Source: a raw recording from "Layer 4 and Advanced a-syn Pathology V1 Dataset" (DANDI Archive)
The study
The authors injected alpha-synuclein preformed fibrils, which seed Lewy-like aggregates, into mouse primary visual cortex (V1) and imaged neuronal calcium there in vivo, in layer 4 at 3-6 months and in other mice at an advanced stage.

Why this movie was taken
It is one of many runs collected to follow V1 activity; nobody chose it for what it shows. Live Scnn1a-Cre:GCaMP8s mouse 1419, 3 months after injection; the file does not say whether it received fibrils or was a control. Two-photon imaging of GCaMP8s, mainly in layer 4 excitatory neurons; it brightens when they fire and does not label aggregates. This is a spontaneous run, not a visual stimulation run. Left: fluorescence, fixed contrast. Right: same field, dF/F above each pixel's 30th percentile in this clip, black 0% to white +79%; fine speckle is noise and embossed edges are tissue motion. Raw rate 10 Hz, 4 frames averaged, so 0.4 s per frame and brief events are blurred; 150 frames, 0-59.6 s, an excerpt (raw frames 934-1533 of 3000). Frames rigidly aligned, smoothed and downsized. Depth and scale not recorded; the view may be rotated or mirrored.

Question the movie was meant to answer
What spontaneous calcium activity, if any, do the labelled V1 neurons show, where in the field, and how does it vary over the minute?

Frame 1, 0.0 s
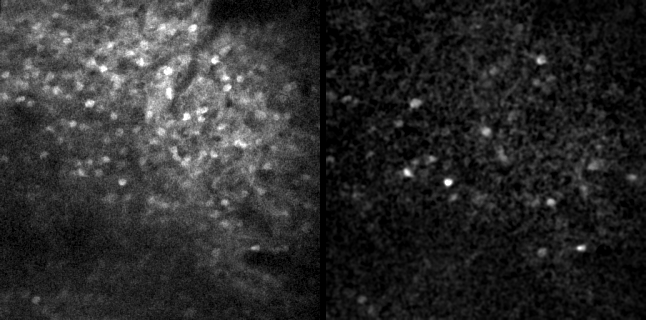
Layer 4 of this mouse's visual cortex is sparsely active as the clip opens: roughly a dozen scattered cell bodies stand above their own baseline in dF/F, while most labelled neurons sit near theirs. The labelled cells are mainly excitatory neurons, which in V1 generally receive thalamic input, excite one another and relay activity to other layers under the restraint of unlabelled inhibitory cells. When one fires, calcium enters through voltage-gated channels, binds GCaMP8s and brightens the soma, then is pumped out. With no stimulus being presented, such firing probably reflects ongoing thalamic and cortical drive and the animal's arousal.

Somata crowd one part of the field amid glowing neuropil, the mesh of dendrites and axons, and thin out toward a dim region; the dark gaps are probably blood vessels or their shadows. A bright soma need not be firing, since expression and resting calcium also set its brightness. The strongest dF/F comes from a few compact somata, two at the sparse margin of the crowd and one beside the lower dark gap. The neuropil is only mildly raised, roughly 4-10% above its usual level in this clip, far below these somata; weak shared input or a slow baseline change could produce that. One frame cannot separate rising from decaying transients. The run tests whether these cells fire independently or together; neither aggregates nor fibril treatment can be read from it.

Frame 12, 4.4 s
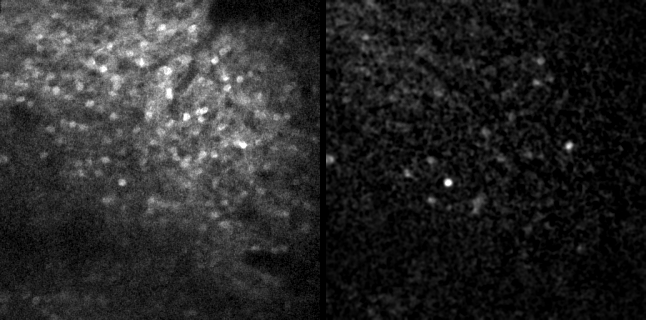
Activity passes between individual layer 4 neurons over these four seconds, rather than rising across the population. Of the opening cells, the one beside the dark gap and one in the crowded region lose most of their signal by 1.6 s, so they were probably clearing calcium after earlier spikes. The brightest marginal neuron dims until about 2.4-2.8 s, then brightens strongly again by 3.6 s and stays high, most simply a renewed burst of firing. Its close neighbour holds until 1.6 s and then fades, while a third cell beside that neighbour peaks at 2.4-2.8 s and subsides. Even near neighbours therefore keep different timing here.

A neuron on the far side of the crowd turns on by 1.6 s and is still raised at 4.4 s. In other work GCaMP8s signals from single spikes decay in well under a second, so this plateau probably reflects repeated spiking. The neuropil shows no strong matching surge, which argues against a large synchronous event.

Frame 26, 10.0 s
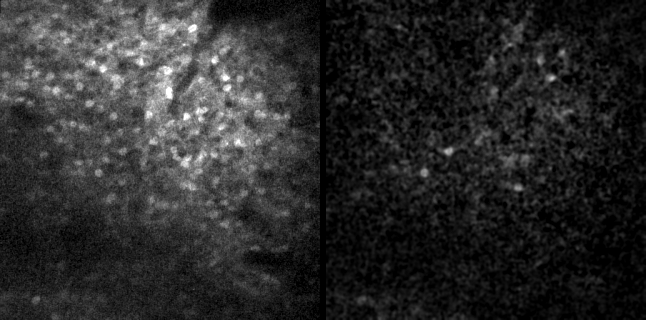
Layer 4 goes through a brief lull, and then a different, weaker set of neurons becomes active. The brightest marginal neuron stays high through 5.2 s, weakens by 6.4 s, lingers to 8.0 s and is near baseline by 9.2 s. The far-side neuron drops faster, mostly between 5.2 and 6.4 s. The marginal cell's tail outlasts a GCaMP8s single-spike decay, so its firing probably tapered off rather than stopping at once.

Around 6.4-8.0 s few somata are raised and the neuropil signal is also low, suggesting less shared input or lower arousal, although tissue motion at 8.0 s may contribute. A cell within the crowd rises by 8.0 s and still shows at 9.2 s. By 10.0 s two other marginal neurons, one at the crowd's lower edge and a few near the dark gap are modestly raised, with a diffuse neuropil increase around them. This hints at weak shared drive, though a small focus shift could mimic the haze.

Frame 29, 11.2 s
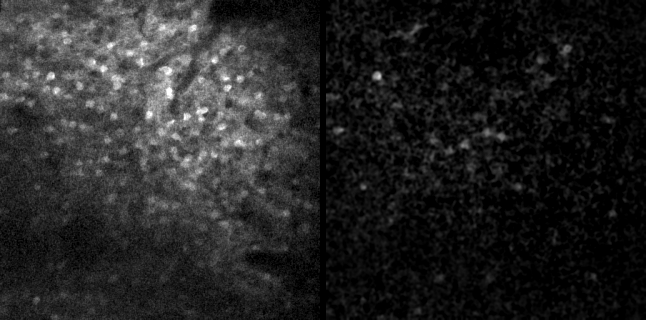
A small group of mid-crowd neurons becomes active together at 10.8 s, as activity passes on from the 10.0 s set. Three nearby somata rise within one 0.4 s frame, beside the upper of the two marginal neurons, which is already raised. Being near-simultaneous, they may share local excitation or thalamic input, though chance overlap is possible and the averaging hides any firing order. Faint lines between them could be active dendrites, but tissue-edge motion would look similar.

On the far side of the crowd, another neuron switches on at 10.8 s, the strongest response here, and remains high at 11.2 s. An isolated neuron at the opposite edge brightens only at 10.8 s, fitting a short spike burst. The lower marginal neuron is lost by 10.8 s; its partner and the lower-edge cell fade by 11.2 s.

The neuropil haze strengthens slightly through 10.8 s, then drops with most somata at 11.2 s. Weak shared input could be ending, but so abrupt a drop could also be a focus shift.

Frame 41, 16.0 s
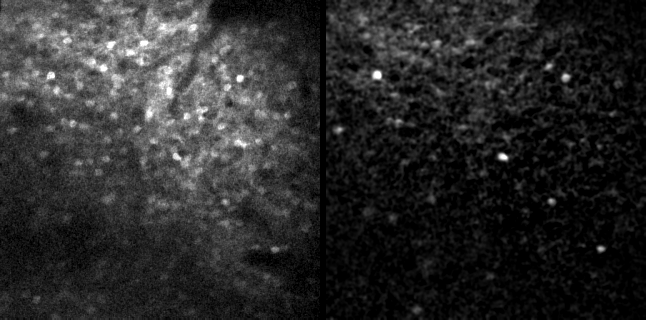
Layer 4 drops into another lull around 12.0-12.8 s, then a few scattered neurons become active and stay active. The mid-crowd group has largely faded by 12.8 s, just as a neuron in the lower crowd begins to rise. It is strong by 13.6 s and still high at 16.0 s, so it is probably spiking repeatedly. A second neuron, across the crowd, turns on by 13.6 s and only partly declines by 16.0 s. A cell beside the lower dark gap climbs more slowly, from faint at 13.6 s to strong at 15.2 s. These staggered starts fit distinct inputs better than one shared volley.

The far-side neuron fades to near baseline by 13.6 s, then recovers from 14.4 s to its strongest level here at 16.0 s, a renewed bout of firing. Neuropil around it also brightens at 15.2-16.0 s, perhaps from local synaptic input, but several somata there dim or blur, so a focus shift probably contributes.

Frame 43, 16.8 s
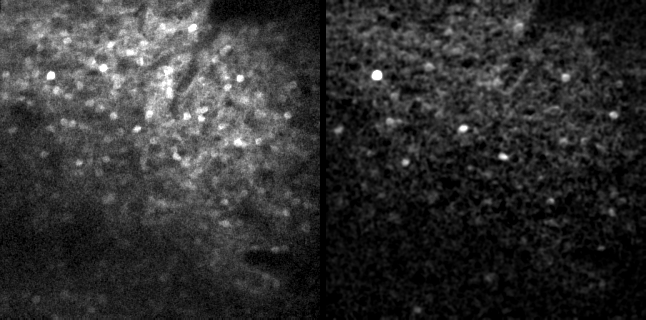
Layer 4 recruits a new set of neurons while two strong ones keep firing. A soma at the sparse margin of the crowd goes from faint at 16.0 s to clear at 16.4 s and among the strongest at 16.8 s, so spikes are probably adding calcium faster than it is cleared. A cell farther into the sparse tissue and another at the opposite edge of the crowd also rise, more weakly. The far-side neuron climbs further, extending its bout, and the lower-crowd neuron stays high with a dip at 16.8 s.

The cell beside the lower dark gap is lost by 16.8 s, completing a stepwise fall from about 50% at 15.2 s. That lasts longer than GCaMP8s needs to clear a few spikes, so its firing probably tapered off rather than stopping at once.

Neuropil rises broadly through the crowd, by about 13-18% in its upper part, hinting at growing shared input or arousal. Somata also sharpen by 16.8 s, however, so refocusing could contribute to the haze and the weaker rises, but less plausibly to the isolated strong marginal response.

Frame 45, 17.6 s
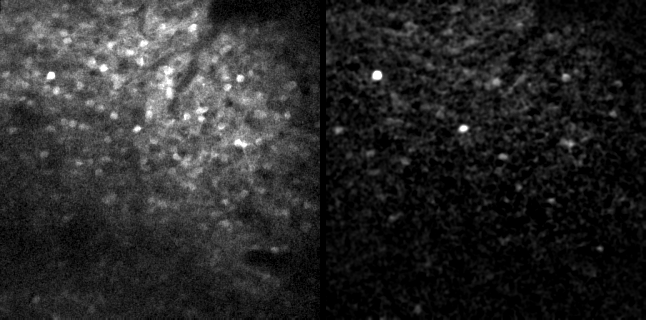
Layer 4 activity narrows back to two strongly active neurons as the broader recruitment at 16.8 s fades. The far-side neuron and the newly recruited marginal neuron both hold near their peaks through 17.6 s. Because GCaMP8s clears quickly, each is probably still spiking, rather than just displaying calcium left over from one burst.

The lower-crowd neuron weakens stepwise at 17.2 and 17.6 s, consistent with its long bout tapering off. The cell farther into the sparse tissue and the one at the opposite edge of the crowd also sink toward baseline, so their spiking was probably brief. One or two crowd somata, including one near the upper dark gap, are only weakly raised.

The neuropil rise recedes over the same 0.8 s, so the possible shared input or arousal did not build into a population event. A small focus shift could add to this broad dimming, but the two steady somata show that those cells' firing does not simply follow the surrounding signal.

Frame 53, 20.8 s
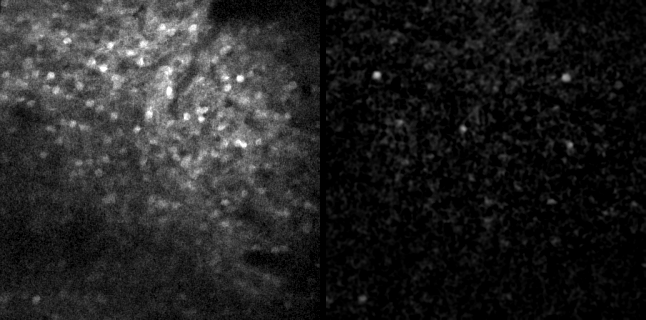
Layer 4 slides into another lull as its long-active neurons wind down at about the same time. The far-side neuron stays near its peak through 19.2 s, then drops in steps to a lower but still clear signal at 20.8 s. The marginal neuron begins to weaken by 18.8-19.2 s and has lost more than half its signal by 20.8 s. Both declines outlast a single-spike GCaMP8s decay, so spiking probably tapered off rather than stopping abruptly.

A neuron in a close pair within the crowd, the same soma that held a plateau at 1.6-5.6 s, is clearly up by 18.0 s, strong through 20.0 s, then fades with them. Overlapping declines hint at falling shared drive, but three cells could coincide by chance. Another neuron, across the crowd, instead strengthens at 19.6-20.0 s and persists more weakly at 20.8 s, so the change is not uniform. A crowd cell near the marginal neuron brightens for a frame or two around 18.4-18.8 s, fitting a short burst.

Neuropil is slightly raised at 20.0-20.4 s, then falls. Many somata remain distinct at 20.8 s, so defocus alone is unlikely to explain the lull.

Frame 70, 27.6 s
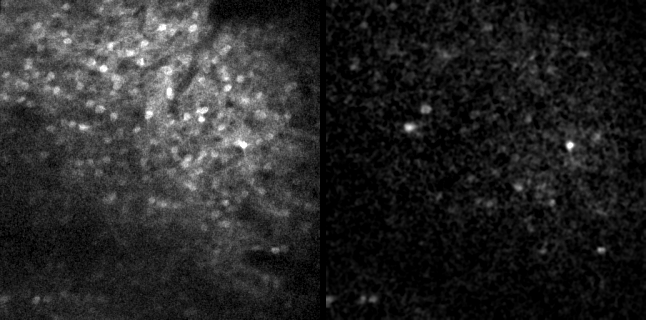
Layer 4 comes out of the lull by passing activity through several neurons in turn, ending with three raised cells, two of them very strong. The two strongest cells at 20.8 s fade while a lower-crowd neuron, quiet then, is the strongest by 22.0 s. Its slow decline through 26.4 s is far longer than GCaMP8s clearance after one spike, so its firing probably dwindled. A cell at the crowd's outer edge stays raised from 22.0 to 27.2 s, then tapers away.

One soma of a bright pair, the cell already active near 2 and 19 s, returns modestly from 24.0 s, then jumps at 26.0 s to a very strong signal that holds at 27.6 s, suggesting a higher spike rate. At the sparse margin a neuron different from the opening pair switches on at 26.8 s and is strong by 27.2 s; a nearby cell joins weakly only at 27.6 s. Their staggered starts give little evidence of one shared input.

Neuropil rises and falls, then brightens in the crowd around the strong paired soma at 27.6 s. Local synaptic drive may be growing, but out-of-focus light from that soma, or a focus shift, could contribute.

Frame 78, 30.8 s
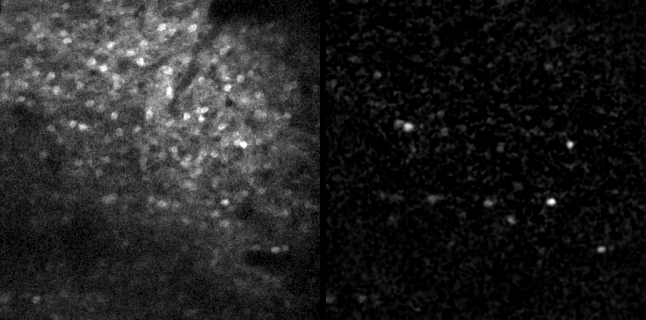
Layer 4 adds two more active neurons to the strong paired soma, each with its own time course, while the background drive seems to recede. A mid-crowd neuron, faint at 28.0 s, is strong at 28.8 s, then fades through 29.6 s and is nearly gone by 30.4 s, fitting a short spike burst followed by calcium clearance. A lower-crowd neuron comes on over the same 0.8 s but strengthens at 29.2 s and stays high to 30.8 s, so it is probably still spiking. Their shared onset fits common input, yet their different durations suggest that each cell's own excitability or synaptic input sets how long it fires.

The paired soma, which ramped up earlier, holds a plateau through 30.4 s, then weakens at 30.8 s but stays strong. The two marginal cells do not stay together: one fades by 28.0 s, while the other dwindles by 29.2-29.6 s and rebounds from 30.0 s to a strong signal at 30.8 s, most simply a second bout.

Neuropil is mildly raised through 29.6 s, then ebbs by 30.8 s, consistent with waning shared input, and the marginal rebound runs against that fall.

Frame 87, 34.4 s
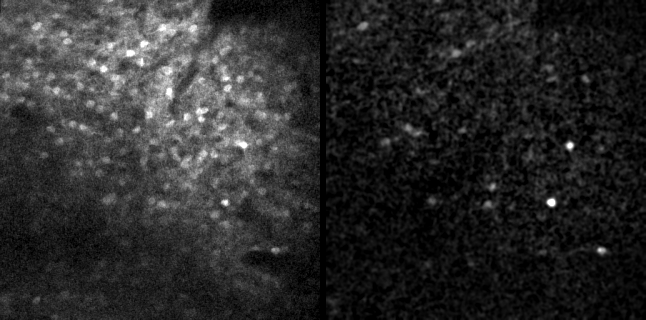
Layer 4 now keeps three separate neurons active for seconds while other cells join only briefly. The lower-crowd neuron dips to about half by 31.6 s, then strengthens and is very strong by 33.2-34.4 s. The paired soma recovers by 32.0-32.4 s and holds, so its weakening at 30.8 s was not the end of its bout. The cell beside the lower dark gap builds to about 32.8-33.2 s and eases by 34.4 s. Each is probably still spiking, and their different courses suggest partly separate inputs.

The marginal neuron's rebound persists through 32.4 s before fading by 33.6 s, as a second bout would. Another crowd neuron is faint at 31.2 s, strong at 32.0 s and nearly gone by 33.6 s, fitting a short burst, though streaks around it suggest some tissue movement.

At 34.4 s, two neighbouring somata and the surrounding neuropil brighten weakly, perhaps from renewed shared drive or a focus shift.

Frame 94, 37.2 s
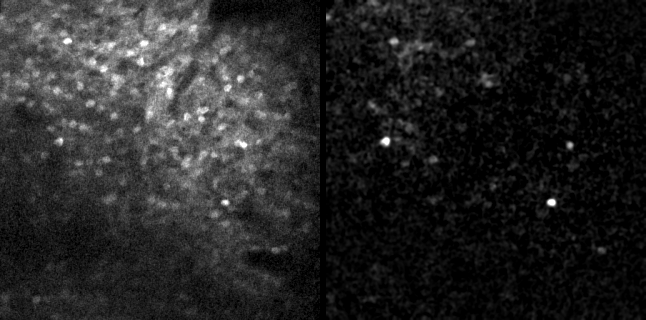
Layer 4 hands part of its activity to neurons on the far side of the crowd while two of its three long-running cells wind down. A neuron at the sparse margin, faint until 35.2 s, strengthens at 36.0 s and is among the brightest by 36.4-37.2 s, so it is probably spiking repeatedly. A crowd neuron some distance away rises over the same period, peaks at 36.4-36.8 s and eases by 37.2 s.

The lower-crowd neuron stays very strong throughout, whereas the ramping neuron and the cell beside the lower dark gap fade gradually from 36.0 s, probably as their spiking slows. The two neighbours faintly raised at 34.4 s persist to 35.2 s, then sink away, so they did not herald a larger event.

Neuropil brightens around the newly active crowd cell and near the upper gap from 36.0 s but not across the field. Regional synaptic drive could explain this and the paired rise, though a focus shift could mimic the haze.

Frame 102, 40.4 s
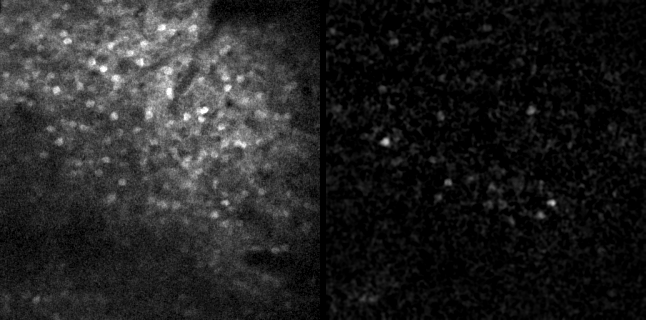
Layer 4 draws down two long-running bouts while weaker neurons near the crowd's sparse margin become active in turn. The newly strong marginal neuron stays strong through 40.0 s and then drops at 40.4 s. The lower-crowd neuron eases by 38.4 s, holds a plateau and falls at the same frame, probably as its spiking slows. The paired soma's faint remnant is lost by 40.4 s.

Two cells of the opening group return in sequence. The one nearer the crowd builds to 38.8-39.2 s and fades as the brightest opening marginal neuron, quiet since about 9 s, rises to about 39.6 s and eases only partly. This sequence may reflect staggered local input, but two cells cannot show that one drove the other. One soma of another close pair in the crowd also climbs from 38.8 to 40.0 s, and a neighbour of the lower-crowd neuron comes on by 40.0 s.

Neuropil brightens broadly at 37.6 s but recedes by 38.0-38.4 s without recruiting a strong population response. Several active cells dim together at 40.4 s while the tissue pattern stays well matched, so waning shared drive is likelier than defocus.

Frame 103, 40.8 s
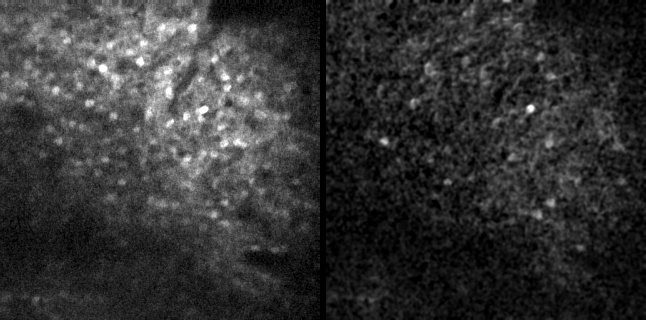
Layer 4 enters its largest population rise of the clip so far, with one crowd neuron firing strongly within it. Neuropil signal climbs by roughly 12-17% through the crowd in a single 0.4 s step, about twice the rise in the sparse tissue, and several scattered somata rise modestly. This is most simply shared synaptic input, perhaps with a jump in arousal. Embossed vessel edges show that the tissue also shifts slightly, which may add some weak rises, but equal or larger shifts elsewhere in the clip bring almost no field-wide brightening, so movement cannot account for the haze.

The raised soma of the close pair goes from modest to the strongest signal in the field, well above its surroundings, so a fresh spike burst is likely. Cells already active do not follow: the brightest cell at 40.4 s, in the sparse tissue, weakens, and one of the two lower-crowd neighbours stands out less from its surroundings. A shared drive therefore does not raise every active neuron.

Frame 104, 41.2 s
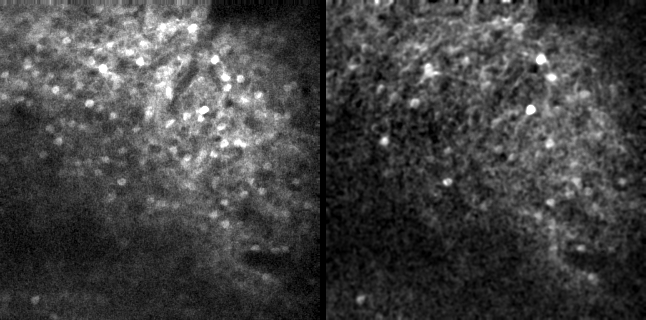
Layer 4 reaches the peak of its population rise, and many more neurons now fire within it. Neuropil stands about 21-31% above baseline across the crowd and 13% in the sparse tissue, and the number of compact spots clearly above their surroundings jumps from about nine to thirty in one 0.4 s step. Two neighbouring somata near the upper dark gap go from weak to among the strongest signals, a far-side crowd cell brightens nearly as much, and the close-pair soma stays very strong. An isolated neuron far out in the sparse tissue and one at the crowd's margin also brighten. This wide recruitment fits shared synaptic input, though most labelled cells still do not join strongly.

Tissue displacement contributes embossed edges, including a dark patch beside one of the gap somata, and may exaggerate some jumps. It could also mean that the animal moved. In other work, however, V1 excitatory neurons in the dark were largely unresponsive to running (PMC5030095), so movement-linked arousal is only one possible source. Fine streaks near active cells could be dendrites or tissue edges.

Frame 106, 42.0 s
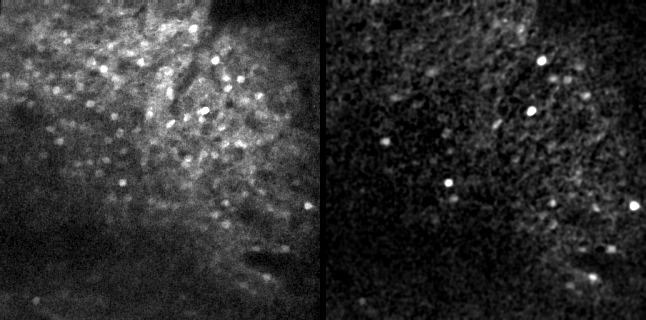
Layer 4 loses its broad background rise while a few neurons keep firing strongly or start. Neuropil is still 17-28% above baseline in the crowd at 41.6 s, then falls to about 8-13% by 42.0 s, so the shared synaptic drive or arousal surge was brief. The close-pair soma and one of the two cells near the upper dark gap stay very strong. The dark patch beside that gap cell disappears while its signal persists, so its jump at 41.2 s was probably genuine spiking rather than displacement. Its neighbour is still strong at 41.6 s but fades by 42.0 s, fitting a shorter burst.

Recruitment shifts as the neuropil peak passes: several cells beside the lower dark gap and toward the outer edge peak at 41.6 s, one frame later than those near the upper gap. A neuron at the crowd's outer edge turns on by 41.6 s and is among the strongest at 42.0 s. The brightest opening marginal neuron climbs steadily, and a cell below the lower dark gap brightens by 41.6 s and holds. These rises against falling neuropil suggest cell-specific input or excitability, perhaps after a shared trigger.

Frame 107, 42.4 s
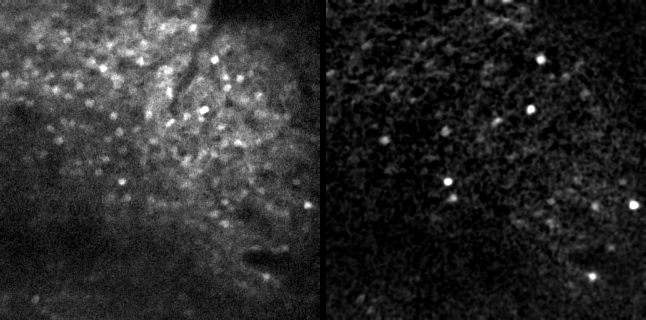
Layer 4 falls further into quiet around a handful of neurons that keep firing. The close-pair soma, the marginal neuron and the outer-edge neuron stay strong, so each is probably still adding calcium through repeated spikes. The cell near the upper dark gap is almost unchanged, and the one below the lower gap strengthens slightly.

Weaker participants drop out instead: a small cluster of raised crowd cells near the upper gap and another above the lower gap lose about half their signal within 0.4 s, fitting brief spiking followed by fast clearance. The other marginal cell, strong since 36 s, also weakens. Neuropil falls with them, to within about 3-8% of baseline, extending the loss of shared drive. The field shifts slightly, so a focus change may deepen these losses.

Two more cells run against the trend: the marginal neuron's close neighbour brightens modestly, as does a crowd-edge soma some distance away. Their rises are small, but against falling neuropil they suggest local, cell-specific input.

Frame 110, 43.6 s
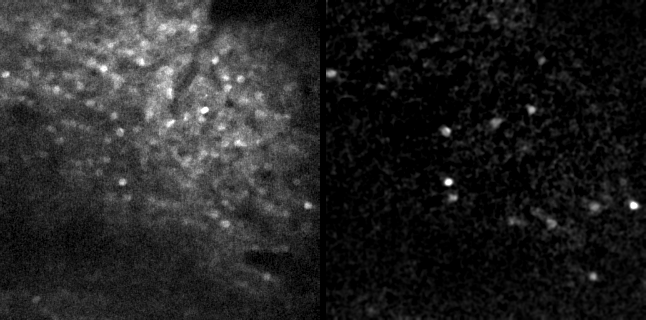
Layer 4 winds down three of its strong bouts while the outer-edge and marginal neurons keep firing. The cell near the upper dark gap is still strong at 42.8 s but weak by 43.2 s and faint by 43.6 s. The close-pair soma and the cell beside the lower dark gap start falling at about the same time but remain modestly raised. The faster loss near the upper gap suggests its spiking stopped more abruptly, whereas the other two probably slowed. Overlapping declines fit waning shared drive, although somata change shape at 43.2 s, so a focus shift may steepen the drop.

The outer-edge neuron shows no clear decline, and the marginal neuron stays strong, arguing against uniform loss of input or defocus alone. A neuron at the far side of the crowd builds from 42.8 s, and a crowd-edge soma above the marginal neuron strengthens at 43.6 s, while another nearby fades out. Neuropil rises briefly in the lower crowd at 43.2 s, then ebbs without strong recruitment.

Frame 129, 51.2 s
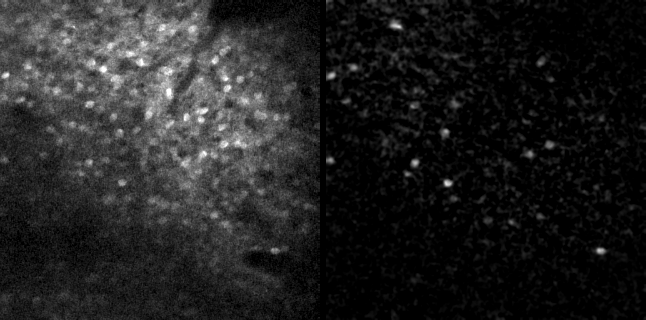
Layer 4 sinks into one of its deepest lulls of the minute, then a different, weaker set of neurons becomes active. The far-side neuron first peaks strongly at 44.4 s and is gone by about 46.8 s. By 46.0 s the close-pair soma, the cell below the lower dark gap and the crowd-edge soma are near baseline. Only the marginal and outer-edge neurons stay strong. Somata remain sharp as neuropil signal falls, so reduced shared drive or arousal explains this better than defocus.

The outer-edge neuron then dwindles until it is lost by 51.2 s, while the marginal neuron weakens but persists; both were probably still spiking for much of this time, at falling rates.

Recovery is staggered. A neuron at the far top of the crowd is raised from 46.0 s; the crowd-edge soma returns and another sparse-margin cell joins by 48.8 s, and the far-side neuron recovers by 51.2 s. This fits separate inputs better than one volley. On the lower gap's upper rim, the cell that fired at 14-16 and 26-37 s returns by 49.2-50.0 s. It has a distinct soma that brightens while neighbours on the rim do not, so this is firing rather than displacement.

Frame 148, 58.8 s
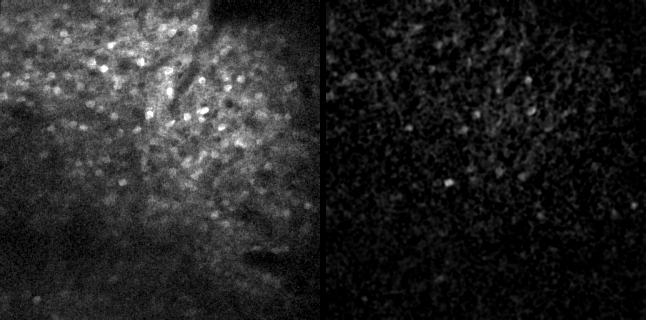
Layer 4 falls into its deepest lull yet, with one neuron still firing, before weak activity returns across the crowd. The far-side neuron fades first, and the crowd-edge neuron follows after a brief return near 53.2 s. The far-top neuron dwindles until about 56.4 s, when a sparse-margin soma, the one active at 27 and 31 s and raised again from 52.8 to 56.0 s, drops away. From 56.8 s the neuropil is almost silent, consistent with a low point in shared drive or arousal.

The marginal neuron is instead strong at 52.4, 54.0, 55.2 and 57.2-57.6 s with dips between, so it keeps firing in repeated surges. Strong firing in such quiet suggests its own input or high excitability. The cell on the lower gap's rim peaks at 52.0 s, dips at 54.0 s, recovers near 55.2 s and is gone by 57.6 s, a second surge rather than one decay.

At 58.8 s neuropil rises broadly and scattered somata, including one near the upper gap, brighten modestly. Shared input may be returning, but different somata come into focus, so a focus shift probably contributes.

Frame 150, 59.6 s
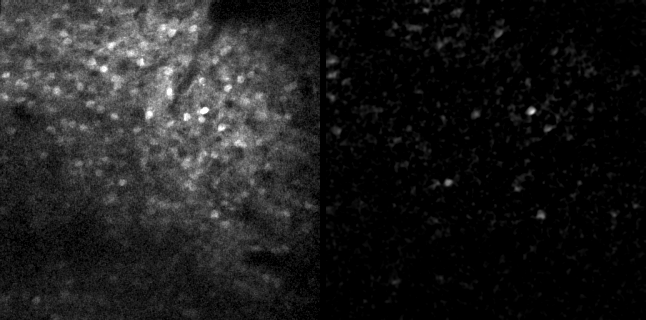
Layer 4 does not sustain the broad return of activity seen at 58.8 s and instead narrows to a few separately firing neurons. Neuropil falls sharply by 59.2 s and further by 59.6 s, so any shared input was brief. Several weakly raised crowd somata vanish with it and the cell near the upper gap fades, a pattern that refocusing could partly explain.

One soma of a bright close pair in the crowd rises against this fall, becoming the strongest signal by 59.2 s and strengthening at 59.6 s, most likely a fresh spike burst. A lower-crowd neuron also climbs in steps, while the marginal neuron weakens but remains active, probably as its spiking slows.

The minute thus ends much as it began, with sparse, staggered bouts in scattered neurons. Most field-wide rises were brief and weak, with one strong exception at 40.8-41.6 s. Outside that event, cell-specific input or excitability probably shapes these bouts more than a shared volley does.

